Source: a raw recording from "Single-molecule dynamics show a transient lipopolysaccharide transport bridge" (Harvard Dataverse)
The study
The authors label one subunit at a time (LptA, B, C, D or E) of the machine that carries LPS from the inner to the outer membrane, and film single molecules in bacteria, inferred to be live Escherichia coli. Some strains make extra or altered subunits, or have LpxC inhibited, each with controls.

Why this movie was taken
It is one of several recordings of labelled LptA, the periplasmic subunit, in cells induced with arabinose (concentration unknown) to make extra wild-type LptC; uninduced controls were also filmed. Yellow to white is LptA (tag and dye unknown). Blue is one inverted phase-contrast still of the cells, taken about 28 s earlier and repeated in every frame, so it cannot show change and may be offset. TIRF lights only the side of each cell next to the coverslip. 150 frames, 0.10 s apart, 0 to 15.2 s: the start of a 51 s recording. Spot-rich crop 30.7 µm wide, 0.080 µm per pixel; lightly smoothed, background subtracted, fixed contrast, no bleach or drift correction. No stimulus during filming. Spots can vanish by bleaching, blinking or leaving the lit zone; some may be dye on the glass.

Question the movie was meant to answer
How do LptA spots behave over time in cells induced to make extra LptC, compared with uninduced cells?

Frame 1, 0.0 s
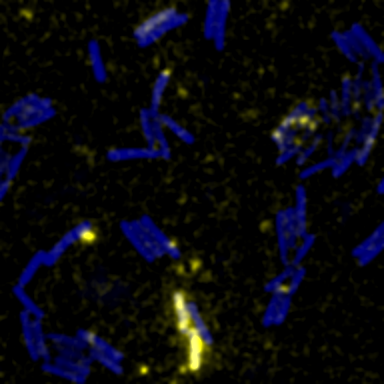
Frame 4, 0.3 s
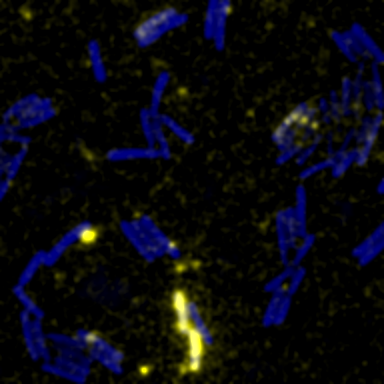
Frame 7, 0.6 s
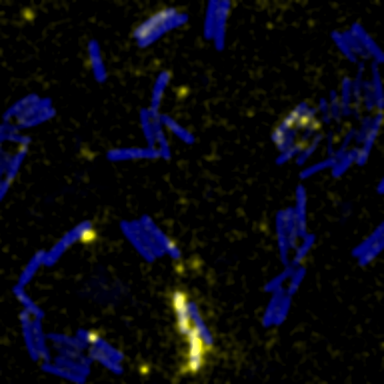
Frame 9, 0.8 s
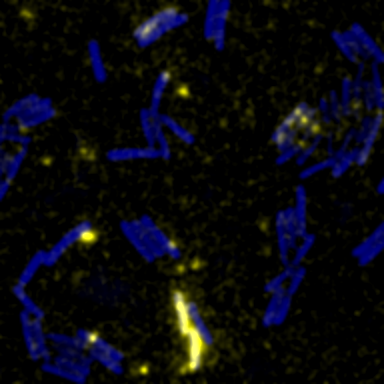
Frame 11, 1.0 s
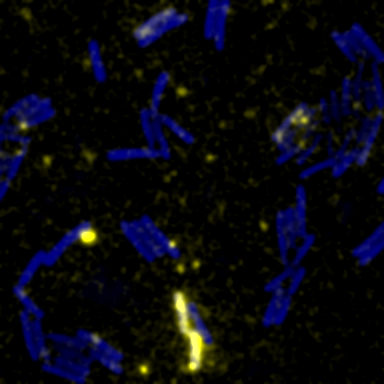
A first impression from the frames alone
Extra LptC may unpin LptA rather than add anchored docking sites. Seen here: drifting and briefly held foci coexist with very few long-held ones. From the earlier companion comparison in the notes, not visible here, about 10% of induced tracks against about 60% of uninduced tracks stayed within 0.1 µm over 0.3 s. Inference: surplus LptC may titrate LptA onto inner-membrane partners that cannot complete a bridge. Labelling density, chosen crops, only two controls and glass dye could also produce the contrast.

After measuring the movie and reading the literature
Extra LptC: smaller share of still LptA spots
In all four films of bacteria making extra LptC, a smaller share of LptA spots stayed still than in two control films, but this looks more like added moving spots than lost still ones, and the films cannot show whether LptA was pulled off its sites.

Missing tests first: the films lack a label calibration, arabinose without the LptC plasmid, and an LptC that cannot bind LptA, so no mechanism can be assigned.

LptA links LptC on the inner membrane to LptD/E on the outer membrane. If surplus LptC pulled LptA off complete bridges, fewer LptA spots should be held. The first reader inferred this from about 10% against 60% still spots.

In 4 of 4 induced films the share of in-cell tracks staying within 0.1 µm over 0.3 s (9-15%) was below both of 2 control films (31% and 23%). The direction holds; the 60% does not, except in a bright subset of one control. Matching local spot density leaves an odds ratio of 2.2 against 2.5, so crowding is not the main cause. Counting each site once narrows the gap to 11-15% against 16-20%, because still control tracks repeat at 12 and 16 sites.

A share falls if still molecules leave or moving ones are added. Sites held at least 2 s were 3.7-8.7 per 100 µm² of cell when induced (29 sites) and 4.4 and 4.0 when not (12 sites); the pooled ratio is 1.49, interval 0.74-3.21. One of 4 induced films is nominally lower than both controls, and two of 4 at a stricter cut. Per track, long holds are rarer when induced (3-6% against 13-16%). In-cell detections are denser when induced (22-43 against 9-14). Adding only simulated moving molecules to the controls brought their share down to 10-21% at similar density and left sites held at least 2 s nearly unchanged. It also raised sites held at least 1 s, so their excess in induced films is no sign of added docking.

The simplest account is more moving signal over a similar set of held sites. Its cause is untested. More label alone should scale both kinds and keep the share; more LptA, loose dye or unpinning hidden by heavier labelling all remain. LptA is degraded without its docking partners (PMC8727689), so more LptC might preserve more LptA, by inference. Excess LptC displaces LptA from a mutant LptF (PMC9972910, a check, nearest paper opened), which makes partner competition plausible.

Excerpting could contribute: these are spot-rich crops of the first 150 frames, each with its own contrast and a static background subtracted, and the record says counts are not comparable. TIRF hides the far side of each cell, and the cell outline is an earlier still.

The source paper could not be opened. Figure 2e-g was filmed for this comparison, so it is probably reported there; that label is inference. Interest is low.

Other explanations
1. Surplus LptC titrates LptA onto mobile inner-membrane partners and unpins it (first reader). For: lower share in 4 of 4; survives density matching; per-track holds of at least 2 s fall three-fold or so. If induced cells simply carried more label, similar held counts would mean fewer held per labelled molecule, which is this reading. Against: absolute held-site density does not fall when pooled, and nothing here shows mobile LptA bound to LptC. Needs label calibration and an LptA-binding-deficient LptC; neither can be tested here. About 0.2.
2. Repeated fixed sites (glass dye, debris or real bridges) and chance with two controls. For: site-averaging shrinks controls to 0.164-0.203; 12 and 16 sites supply their still tracks. Against: control off-cell sites held at least 2 s are sparse (0.2, 0.8 per 100 µm², against 4.4, 4.0 in cells). About 0.2.
3. Extra LptC adds docking sites. For: sites held at least 1 s are denser in 4 of 4 induced movies (16-39 against 11 and 9). Against: adding slow simulated molecules alone raised this count in controls from 10.6 to 21.2 and from 8.8 to 28.7, so it is not evidence of docking. About 0.05.
4. Arabinose itself, without LptC: no such movie, not testable. About 0.05.

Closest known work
Source paper PMC10842706: tried, could not be opened; same comparison by design, content unverified.
Nearest paper opened: PMC9972910 (passages). LptC overexpression abolished cross-linking of LptA to the mutant LptF-R212G. Same: excess LptC changes LptA's inner-membrane contact. Different: mutant LptF, bulk cross-linking, no mobility or hold times.
PMC8727689 (opened, passages): LptA is degraded when a docking site is missing or LPS synthesis is blocked. Same: LptA level depends on assembly. Different: depletion, western blots.
PMC7237710 (opened, passages): two-hybrid assay of LptC-LptA under thanatin. Different assay and perturbation.
PMC4986956 (opened, passages): LptF suppressors of LptC loss; little overlap.
PMC12738788 (opened, passages): Pseudomonas structures; nothing on this. PMC13742822: abstract only.
What would be left as new: single-molecule LptA mobility under wild-type LptC excess, if the source paper does not already report it, which is unlikely.

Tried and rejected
First thought, crowding as the artefact behind the contrast: overlays supported it, density matching did not (odds ratio 2.48 to 2.20), so it was dropped as the main cause. Sites held at least 1 s as evidence of added docking: rejected, since moving molecules alone raise them. Drift and duplicate frames: not a problem. Pixel time-correlation: the fluctuating part decays alike in all movies (0.70-0.79 of lag 1 at lag 2, 0.40-0.46 at lag 5); fixed share 0.67 and 0.73 uninduced against 0.37-0.52 induced, agreeing with a larger moving part, but it includes autofluorescence and glass. Injection: fixed spots score 0.82-0.97 within 0.1 µm and movers of 0.05-0.15 µm²/s 0.02-0.19, but real off-cell spots score only 0.16-0.44, so injection without shot noise overstates precision. SNR bins: the control excess is uneven and absent at SNR 16-22 (0.06, 0.12 against 0.08-0.13), small counts.

